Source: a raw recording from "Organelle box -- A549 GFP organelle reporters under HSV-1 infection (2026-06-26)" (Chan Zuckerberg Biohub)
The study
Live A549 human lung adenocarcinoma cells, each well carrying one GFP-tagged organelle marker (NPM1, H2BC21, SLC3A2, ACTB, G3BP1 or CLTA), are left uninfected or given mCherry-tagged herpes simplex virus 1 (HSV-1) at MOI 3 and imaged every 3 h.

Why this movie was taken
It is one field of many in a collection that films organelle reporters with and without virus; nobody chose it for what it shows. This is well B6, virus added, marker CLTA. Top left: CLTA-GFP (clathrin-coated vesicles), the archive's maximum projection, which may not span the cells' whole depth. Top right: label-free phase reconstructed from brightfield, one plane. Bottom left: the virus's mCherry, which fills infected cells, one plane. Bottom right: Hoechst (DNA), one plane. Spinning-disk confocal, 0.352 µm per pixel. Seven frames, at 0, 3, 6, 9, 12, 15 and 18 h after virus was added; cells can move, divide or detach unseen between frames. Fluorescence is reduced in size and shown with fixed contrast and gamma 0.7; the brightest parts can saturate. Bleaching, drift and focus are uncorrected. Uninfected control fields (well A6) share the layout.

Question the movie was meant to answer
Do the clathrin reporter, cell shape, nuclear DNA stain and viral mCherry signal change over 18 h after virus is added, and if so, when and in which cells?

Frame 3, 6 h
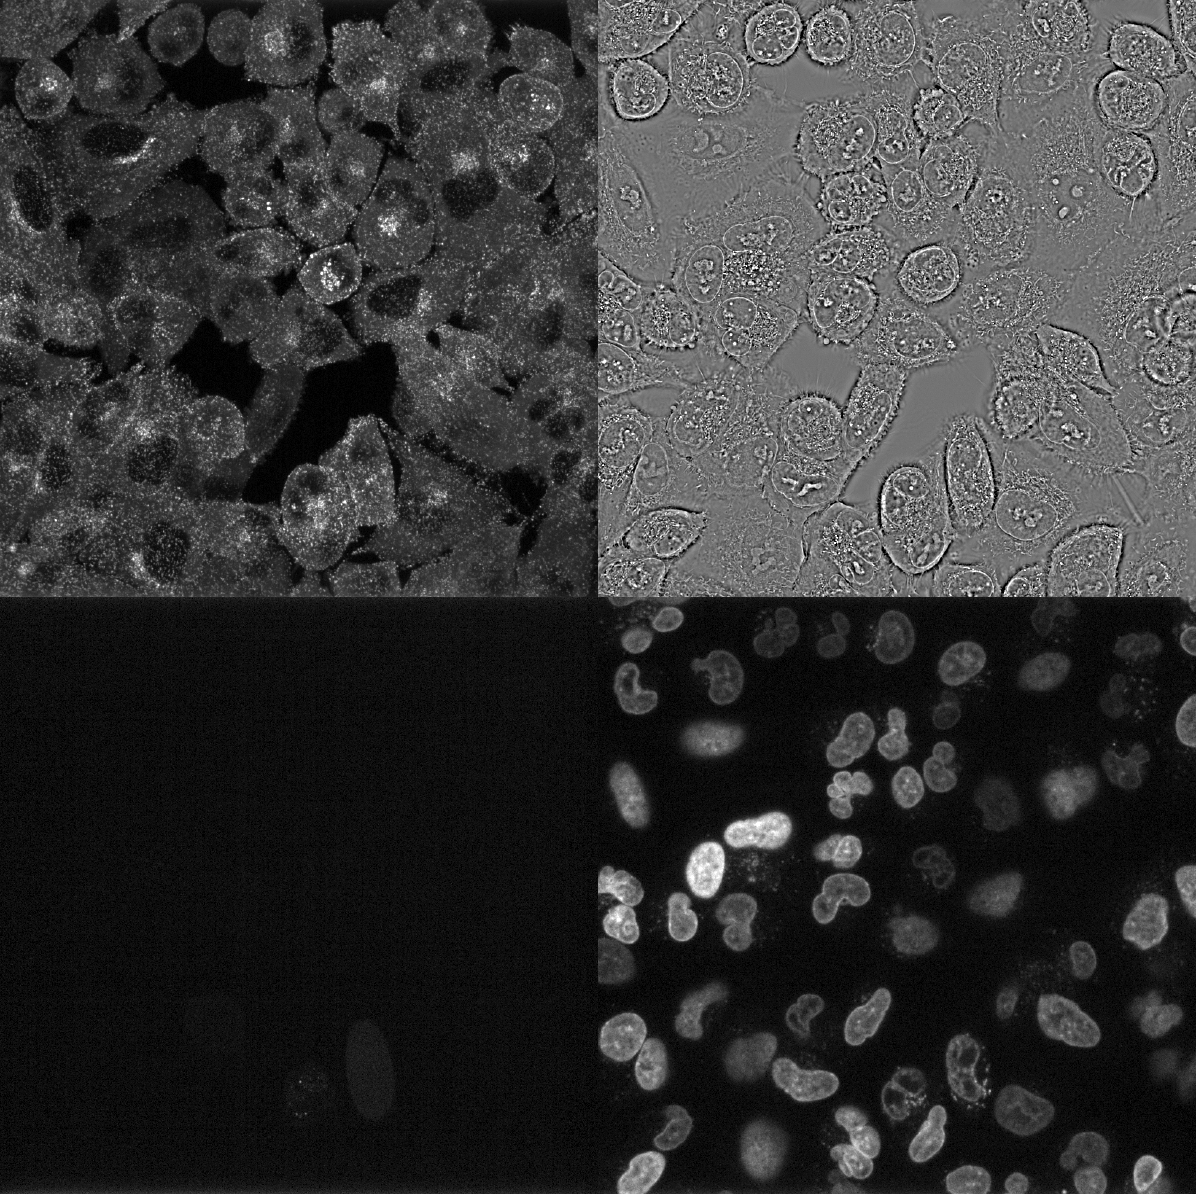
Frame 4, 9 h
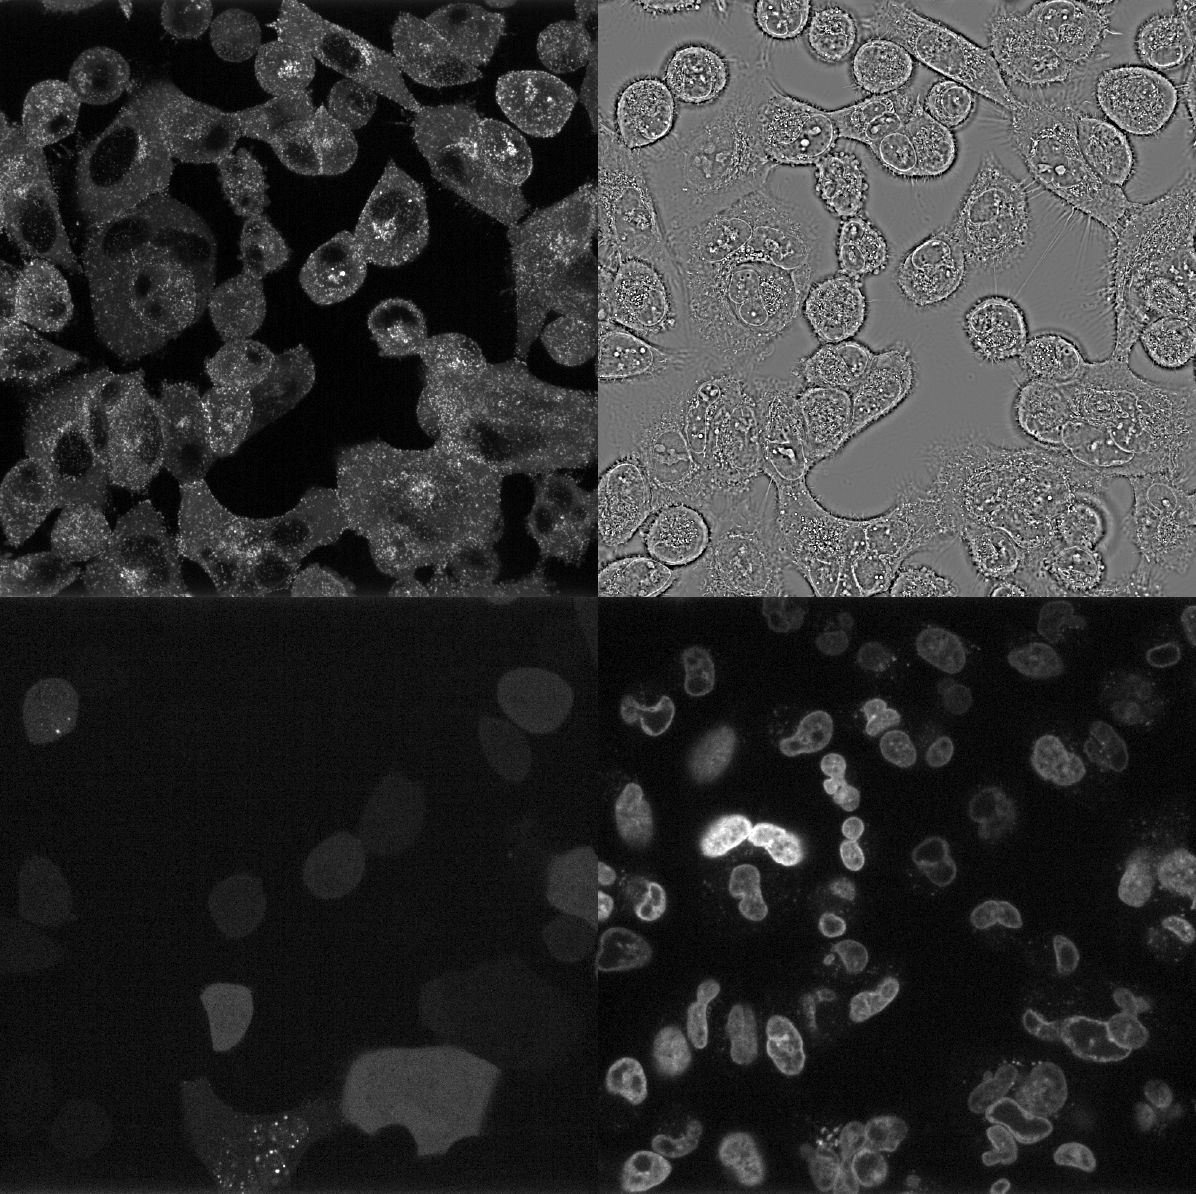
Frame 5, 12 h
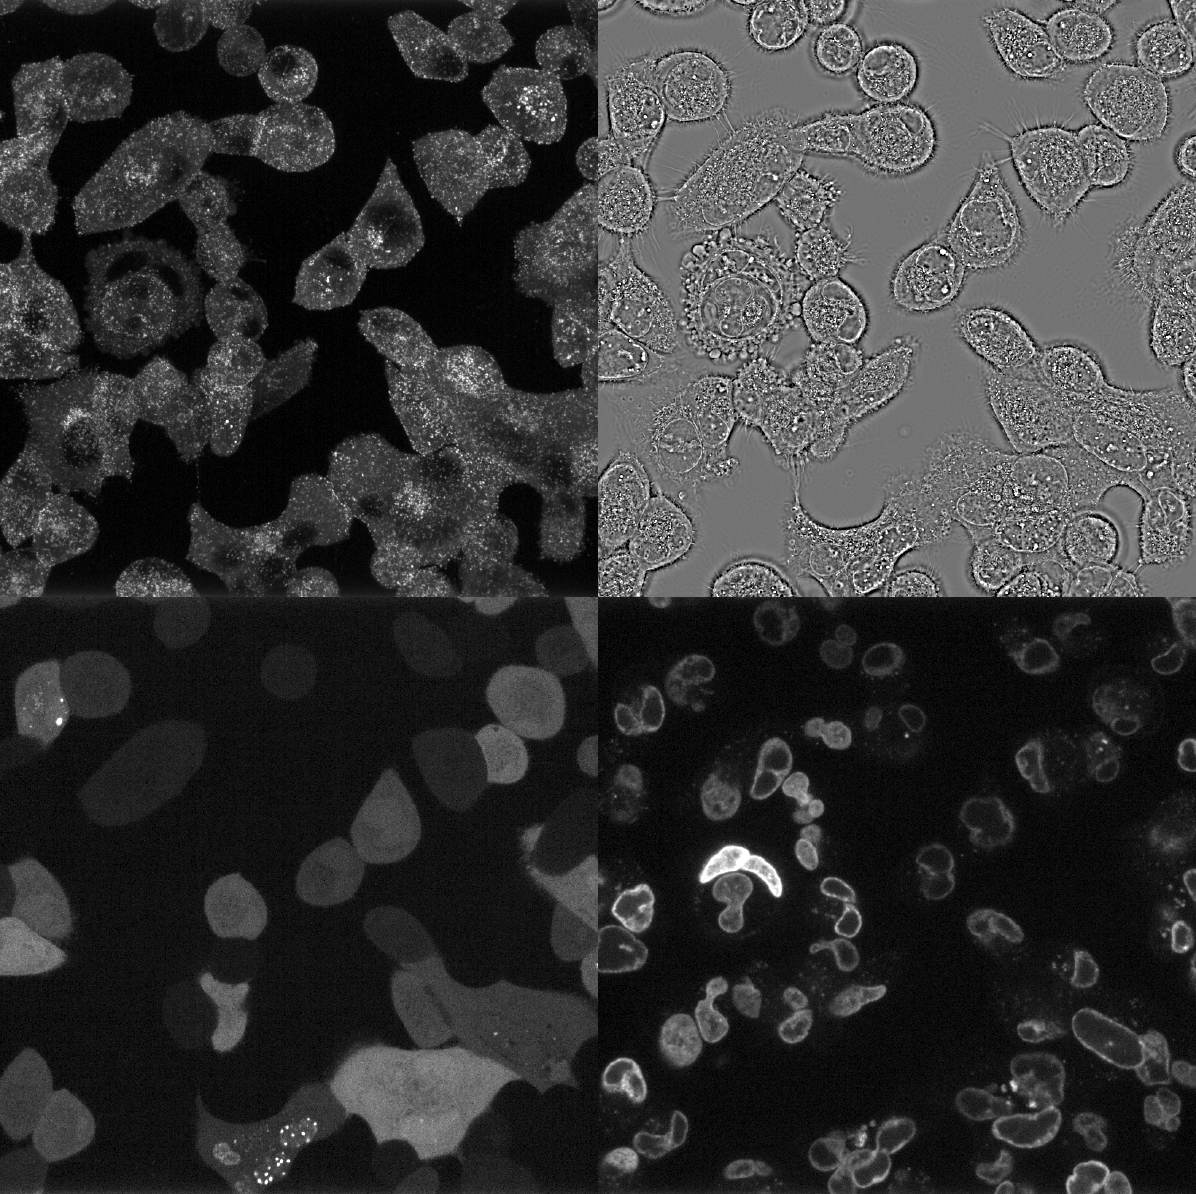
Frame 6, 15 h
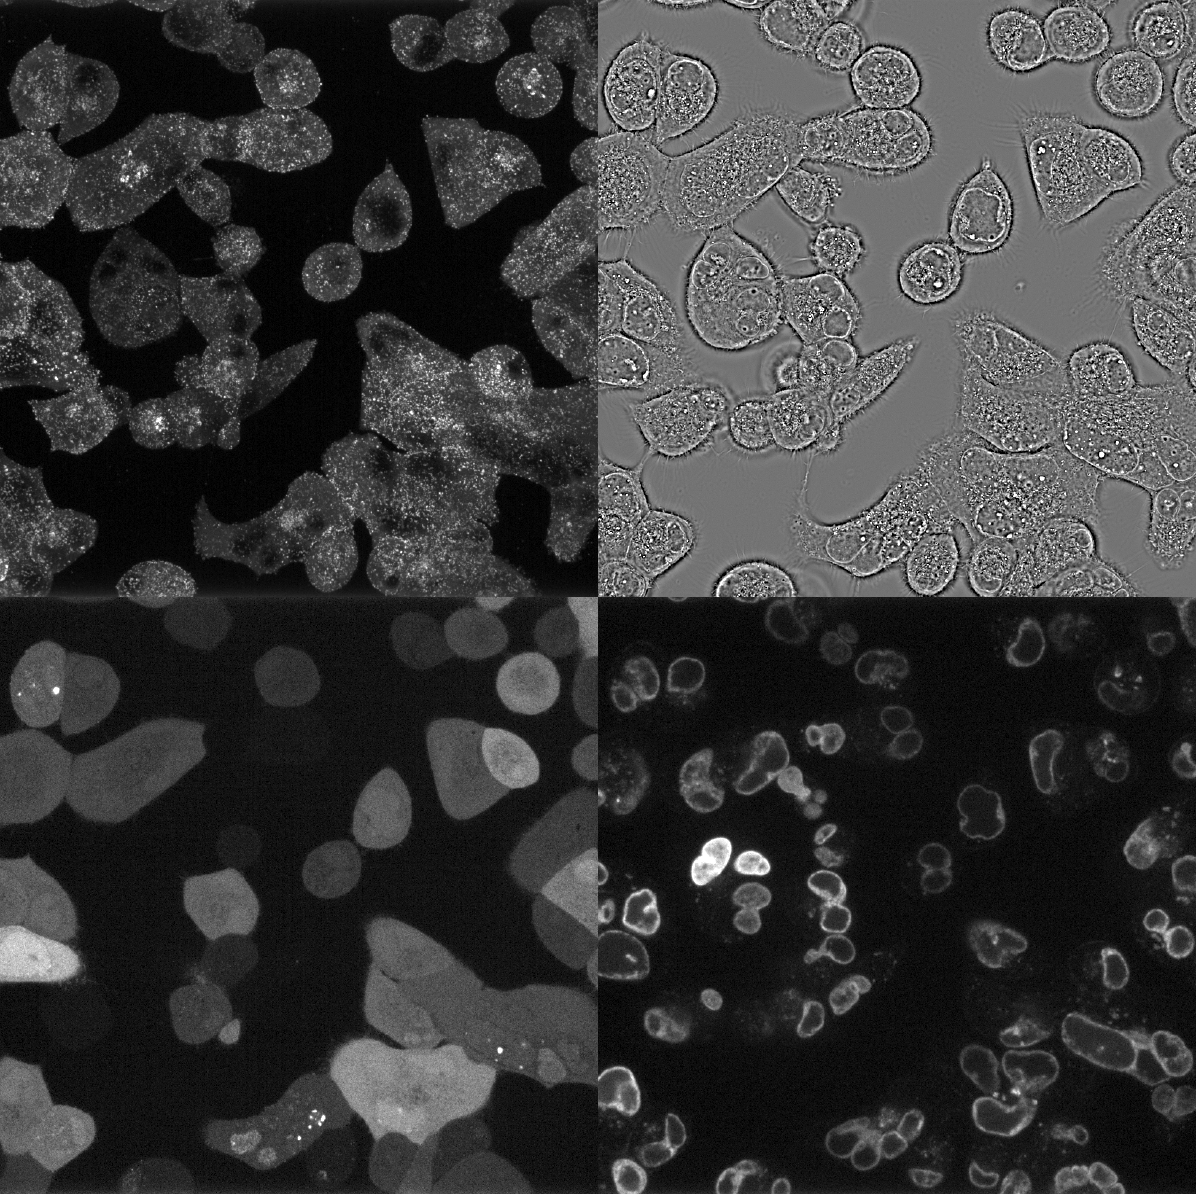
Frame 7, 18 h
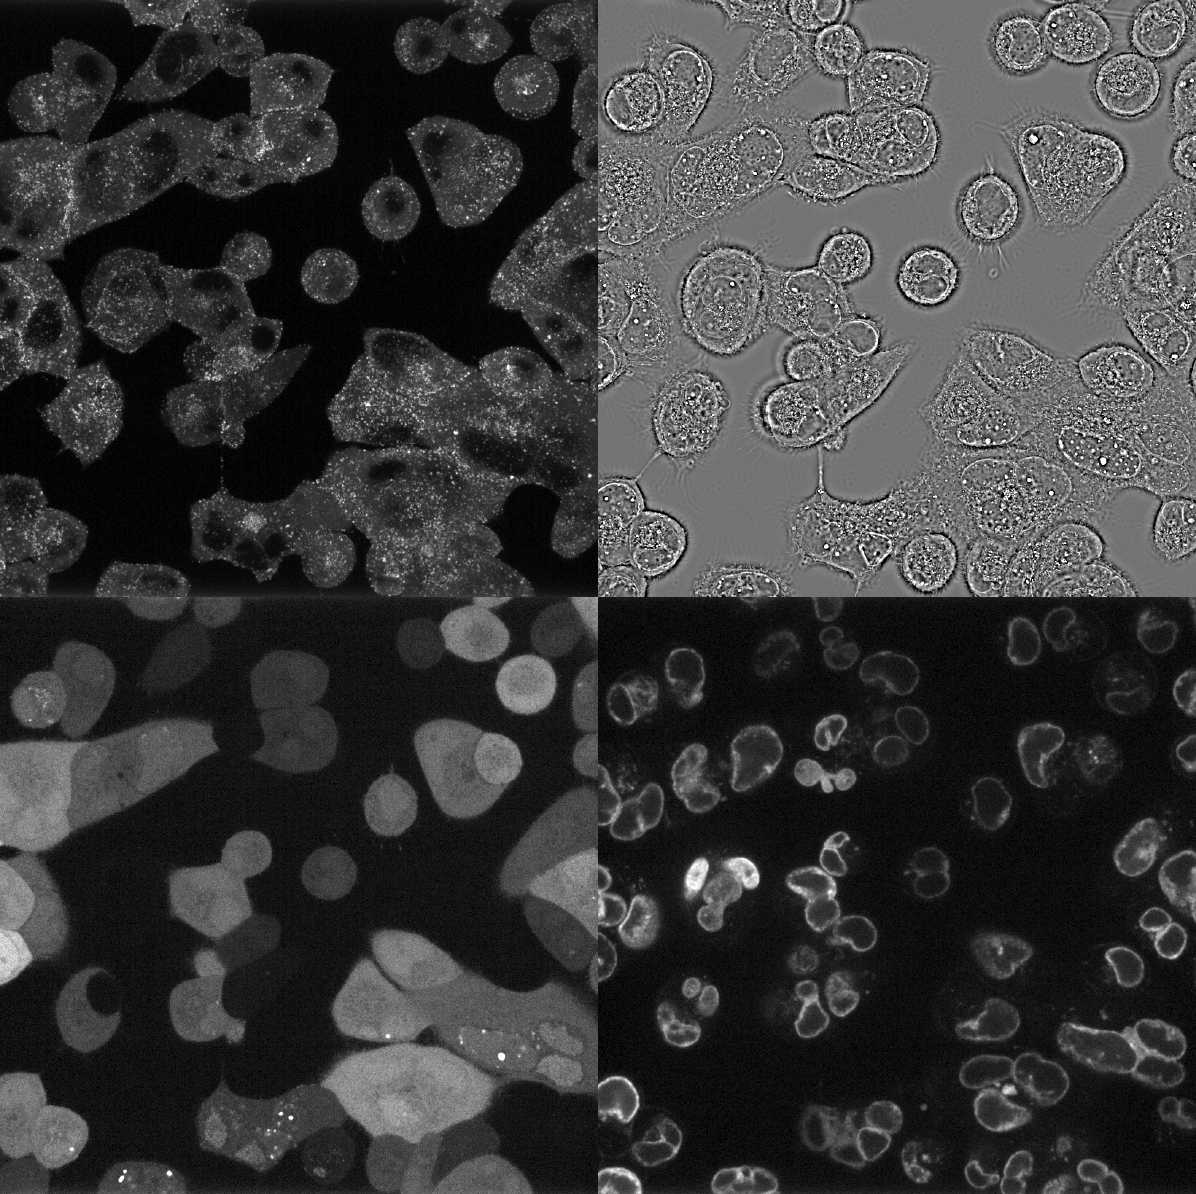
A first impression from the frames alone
An uninfected-looking binucleate cell appears to enclose a neighbour, with its nuclei bending into crescents and then recovering. Seen: the dumbbell nucleus lies beside the two bright nuclei at 6 h. At 9 h its cell has a round outline within the larger cell. At 12 h the bright nuclei are thin crescents capping the inner cell while the outer margin blebs. At 15 h the margin is smooth and the nuclei are ovals, and at 18 h the dumbbell nucleus sits between them, still intact. Established knowledge: a crescent host nucleus is typical of cell-in-cell structures, and entosis is favoured by lost adhesion. Inference: infection-driven loss of adhesion around the cell may push neighbours into cells that are not expressing virus. The recovery of nuclear shape without digestion suggests a reversible or stalled event. Blebbing of the outer rather than the inner cell is unexpected. Overlap in a single plane or projection remains possible.

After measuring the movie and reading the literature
One cell appears nested inside another, bending nuclei
In one lung-cell culture given herpes virus, a large two-nucleus cell with no clear viral signal appears to take a living neighbour inside it, or into a deep pocket, between 6 and 9 hours; its nuclei are pressed into crescents by 12 hours and only partly relax, while the neighbour's nucleus stays intact.

The test that would settle this, a z-section showing whether the inner cell is sealed inside the host, cannot be run on single planes and a projection. What follows rests on one event in six movies.

In this field most A549 cells round up and pull apart from 6-9 h after virus is added, and many turn red. A large cell with two very bright nuclei stays without clear mCherry. At 3 and 6 h a cell with a dumbbell nucleus lies beside it, with its own outline and, at 6 h, a free edge. By 9 h that outline is a disc within the large cell. At 12 h it is closed, about 27 µm across, and the host nuclei bend around it; one is 6.6 µm thick and 3.15 times longer than thick, while the host margin blebs. The first reader's observation stands.

Is it enclosure? The CLTA step at the disc edge (15 of 16 sectors at 12 h) looks persuasive but is not proof: a rounded control cell on the monolayer shows it in 13 of 16, so the projection alone can produce it. Phase-ring strength is half that of this control but close to a probable overlap in B6_15. The stronger evidence is that both cells' nuclei are sharp in one Hoechst plane, where the control cell's nucleus is dim and blurred, and that two nuclei are pressed towards the inner outline. I put cell-in-cell at about 60%, an open cup at 27% and overlap at 10%. Cups or notches in red cells occur in 3 of 3 other infected movies, which favours the cup; the full picture occurs in 0 of 5 other movies.

Recovery is partial. Outlines are rounder at 15 h, but in-plane area falls from 434 µm² at 6 h to 257 at 15 h and 180 at 18 h, and one nucleus is indented again at 18 h. The inner outline is unclear at 15 h and reaches the host's edge at 18 h, so exit, rotation and focus shift all fit. The inner nucleus shows no breakdown through 18 h. Reviews report inner cells living many hours and 12-18% released in two lines.

The link to infection is untested. Both cells sit at mCherry background until 15 h; the host is about 2 grey levels above it at 18 h, from glare or weak expression. Two control fields showed no clear case, but they are flatter, more crowded and lack mCherry.

Crescent host nuclei are described in entosis (nearest opened paper PMC7563411), and entosis among adherent cells is known. New here is only a probable instance in an HSV-1-exposed culture. The archive's 3D phase and GFP stacks could test enclosure.

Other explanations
1. Deep cup (inner cell nested in the host but open above or below), about 0.27. For: cups or notches seen in 3 of 3 other infected movies and once more in the main field; near-complete mCherry ring in B6_15 at 15 h; shared margin at 18 h. Against: closed contour at 9 and 12 h. Not distinguishable here.
2. Simple overlap, one cell lying on the other, about 0.10. For: the CLTA step occurs in overlap too, and the phase ring overlaps with one probable overlap case. Against: same-plane sharpness of both cells, strong bending of two nuclei towards the inner outline.
3. One trinucleate or fused cell, about 0.03. Against: separate cells at 3-6 h; unequal Hoechst; sharp CLTA step.
Contraction of the blebbing host may add to nuclear bending, but the concavity faces and fits the inner outline.
On cause: spontaneous or mitotic entosis is not excluded, though the inner cell was in interphase at 3 and 6 h. Infection without visible reporter is not excluded in either cell.

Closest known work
Nearest: PMC7563411 (passages opened), entosis review with BxPC3 data. Same: crescent host nucleus, rounded inner cell, many inner cells without degeneration, adherent culture. Differs: no infection, not A549, static images.
PMC5505699 (passages opened): entosis among adherent epithelial cells through rounding driven by mitosis or Cdc42 loss. Differs: inner cell here was in interphase; virus present.
PMC9102690 (passages opened) and PMC10907354 (passages opened): inner cells live for many hours and 12-18% are released in two lines; PMC9102690 also states host nucleus deformation.
PMC13677699 (search abstract only): entosis gene signature in lung adenocarcinoma.
Left as new: one probable instance in an HSV-1-exposed A549 culture with a reporter-negative pair. No HSV-1 cell-in-cell report appeared in searches of open titles and abstracts, which is weak evidence of absence.

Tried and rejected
CLTA step as proof of enclosure: rejected, because an overlapping control cell shows it in 13/16 sectors. Phase-ring strength: separates the A6_6 overlap but not the B6_15 one, so only weak support. Hoechst concavity detector: flagged the event at 9 and 12 h but also many ordinary kidney-shaped nuclei, output cut off, no usable counts. Ray-based mCherry embrace index: found visible cases but also nuclear and neighbour false hits, not reported as a rate. GFP depth test in the inner nucleus: ambiguous. Outer-cell area: discarded, neighbours merged. Control candidates in A6_3 and A6_6 inspected and not judged cell-in-cell. Clean nuclear recovery: rejected. One search refused for lack of quota.

